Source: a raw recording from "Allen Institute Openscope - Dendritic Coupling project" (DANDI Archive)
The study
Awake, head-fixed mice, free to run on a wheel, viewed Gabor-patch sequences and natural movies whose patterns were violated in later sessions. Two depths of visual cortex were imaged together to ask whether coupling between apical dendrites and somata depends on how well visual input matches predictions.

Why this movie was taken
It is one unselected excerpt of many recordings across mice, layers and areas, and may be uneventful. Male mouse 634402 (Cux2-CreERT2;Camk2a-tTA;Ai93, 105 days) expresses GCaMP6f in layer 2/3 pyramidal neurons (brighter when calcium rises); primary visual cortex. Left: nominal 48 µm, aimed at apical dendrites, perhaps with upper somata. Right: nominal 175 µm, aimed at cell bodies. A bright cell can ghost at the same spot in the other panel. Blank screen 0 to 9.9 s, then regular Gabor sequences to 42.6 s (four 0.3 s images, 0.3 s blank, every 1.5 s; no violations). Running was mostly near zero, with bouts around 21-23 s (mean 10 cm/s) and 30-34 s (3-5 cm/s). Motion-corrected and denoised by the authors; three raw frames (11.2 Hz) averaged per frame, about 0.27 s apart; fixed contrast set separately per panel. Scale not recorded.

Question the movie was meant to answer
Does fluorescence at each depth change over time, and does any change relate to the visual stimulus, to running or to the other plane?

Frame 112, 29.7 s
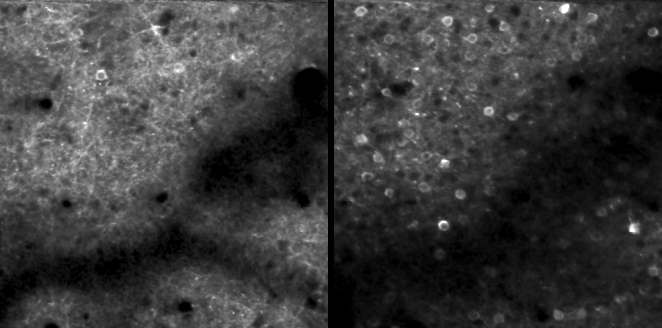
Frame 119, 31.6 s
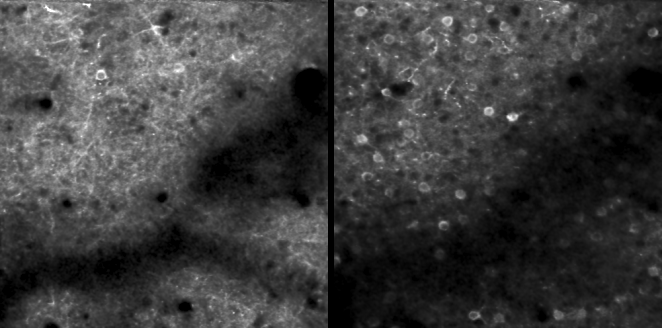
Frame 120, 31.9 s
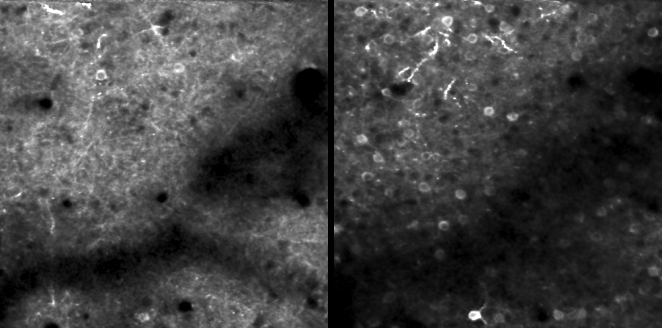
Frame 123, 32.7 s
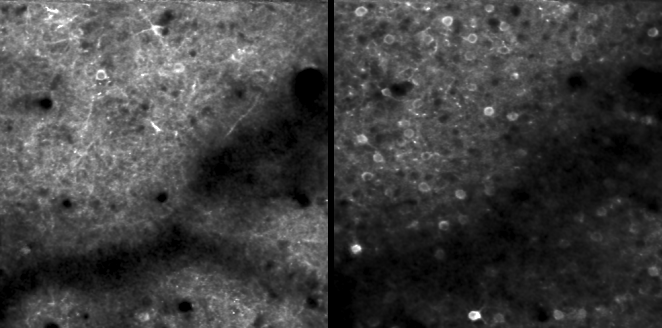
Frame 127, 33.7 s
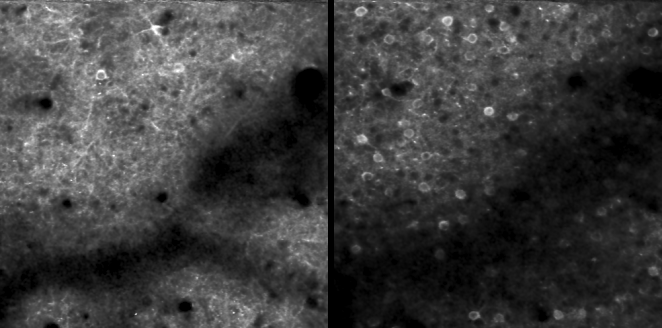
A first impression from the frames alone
Widespread dendritic calcium event at somatic depth, coincident with superficial branches but with no visible parent soma. Knobbly branches are faint but clear at 31.6 s, saturated at 31.9 s and nearly gone by 32.4 s, while ring-shaped somata among them keep their appearance. That argues against a simple focus shift creating the branches. Their decline is faster than many somatic bursts here, as high surface-to-volume ratio would favour. Strong superficial branches at the same field edge peak together, making this the best candidate for one neuron sampled at two depths, but they later diverge. Backpropagation and a dendritic spike cannot be separated.

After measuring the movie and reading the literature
Dendrites flash together around a glowing hub
For about a second, a set of dendrites in a mouse's visual cortex lit up together around a glowing spot inside the picture, probably branches of one neuron whose cell body lies at or just outside the focal plane, although nobody has traced them.

First, the limits. This is one event in one excerpt. Nobody traced the branches, and no z-stack or unaveraged frames were available, so cell identity and cause are untested. A test of whether the branches share one centre came out weak: 6 of 11 segments point within 20 degrees of it, p = 0.09 against random rotation.

The flash itself is real. Fourteen dendrite-like pieces in the deeper plane appear at about 31.9 s; 10 peak in the same frame, 3 one frame later, and 1 is a plateau at the image edge. Their mean rises from nothing to 10.7 and then 44 robust SD, and falls to 10 within two more frames. The whole set never recurs, although 2 of 14 pieces fire separately. The image did not shift. Averaging three frames and denoising blur the timing, but would not plausibly create branches this bright.

Two parts of the first reading need changing. Centres above the picture fit worse than one near row 20 inside it. And the centre is not empty: a soma-sized haze there is far brighter than 99% of unmasked pixels (574 against 216), beside an in-focus ring soma that brightens and peaks one frame later. I think most of the pieces belong to one layer 2/3 neuron (about 70%), with several co-active neurons the main alternative (25%).

Whether the ring soma is the parent is open. It lies at the fitted centre, but 1 of its 2 transients, at 0.8 s, had no dendritic partner (z 8.1 against 0.1). The haze points to a hidden neighbour, but its time course cannot be told from nearby neuropil. I put the hidden neighbour at 45% and the ring cell at 30%.

The superficial link is weaker than claimed. Three superficial pieces lie 14-53 pixels from the hub and are not ghosts, since they lack bright sources below. Others up to 280 pixels away peak in the same frame, and the frame ranks third of 149 for superficial activity, so a population burst explains the coincidence equally well. Pieces B and C also fire without the deep set.

Elsewhere, dendrite-only superficial flashes appear in 3 of 5 movies, all layer 5. Branches around a visible bright soma appear in 2 of 5 somatic panels; a hub without one in 0 of 5.

The nearest work I opened, PMC6974354, reports branch-wide transients with faster dendritic than somatic kinetics in awake V1 layer 5; PMC9233502 finds shared activity among L2/3 tuft branches of one cell. What remains is one untraced layer 2/3 example: ordinary in kind. Backpropagation and a dendritic spike cannot be separated.

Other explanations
(a) In-focus ring cell at (20,112) is the parent, its soma peaking a frame later than its dendrites. For: it lies at both fitted centres; its ring pattern scales 0.31-0.36 at f120-121. Against: 1 of its 2 transients (f4) had no dendritic partner, though a small event may fail to reach dendrites. About 30%. (b) Several neurons active together in the running bout (30-34 s). For: 4 of 14 pieces differ in peak frame, 2 of 14 fire separately, segment convergence not significant, and superficial activity is high. Against: same time course in 10 of 14 and the hub haze. About 25%. (c) Dendritic regenerative event with weak somatic output: not separable at 0.27 s; overlaps all others. (d) Ghosting: bright somata bleed right to left at about 0.1-0.4 with a (+2,+3) px offset, and deep dendrites at about 107/1123 = 0.10. The main superficial pieces (4,84), (9,52), (39,100) have sources of 122, -28, -269 under signals of 873, 715, 616, so they are not ghosts; (49,104), (49,36) and (317,144) probably are (gain 0.20-0.26). About 3% for the deep event. (e) Focus or motion shift: below 2%.

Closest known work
Nearest opened: PMC6974354 (passages): awake mouse V1 layer 5, paired planes 170 um apart; widespread highly correlated branch transients, slower kinetics in soma than dendrite, and about 40% of somatic events not detected in the distal tuft. Same: area, awake state, global branch events, kinetics order. Differs: layer 5 apical tree, mainly GCaMP6s, identified neurons. What is left as new: nothing established; only one untraced layer 2/3 example.
PMC9233502 (passages): L2/3 tuft (30-80 um) and basal (150-250 um) dendrites, traced; tuft branches of one cell usually share activity, single-branch events occasional. Differs: auditory cortex, anaesthetised.
PMC7001879 (passages): large dendritic events in awake barrel-cortex tufts (stated for layer 5; L2/3 tufts also active), possibly including backpropagation. Differs: apical tufts, reward task.
PMC10192216, PMC10860604 (passages): sister datasets, same mouse lines.
PMC6879601 (abstract only): V1 L2/3 dendrite ablation.

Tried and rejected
Focus or motion shift: zero shift. Whole-event ghosting: correlation at ghost offset 0.18, main superficial pieces lack sources. Random-rotation test of a common hub: p = 0.09, so convergence is suggestive only. Repeats of the whole set: none; 2 of 14 single pieces repeat alone. Stimulus locking: one event, f119-120 at 0.69-0.95 s into a 1.5 s sequence, untestable. Running: falls inside a bout, n = 1, untestable. Superficial coincidence as proof of one neuron: rejected; 16 of 148 frames have 8 or more superficial pieces, in five bursts, and f120 ranks third of 149 for active superficial pixels. Processing as cause: three-frame averaging blurs onset order to 0.27 s and could hide or create a one-frame lag; author denoising could smooth or spread the haze and sharpen branches, and was not testable; clipping affects at most 7% of branch pixels; downsizing and trimming hide what lies beyond the top edge. None of these would plausibly produce branches 44 SD above baseline.

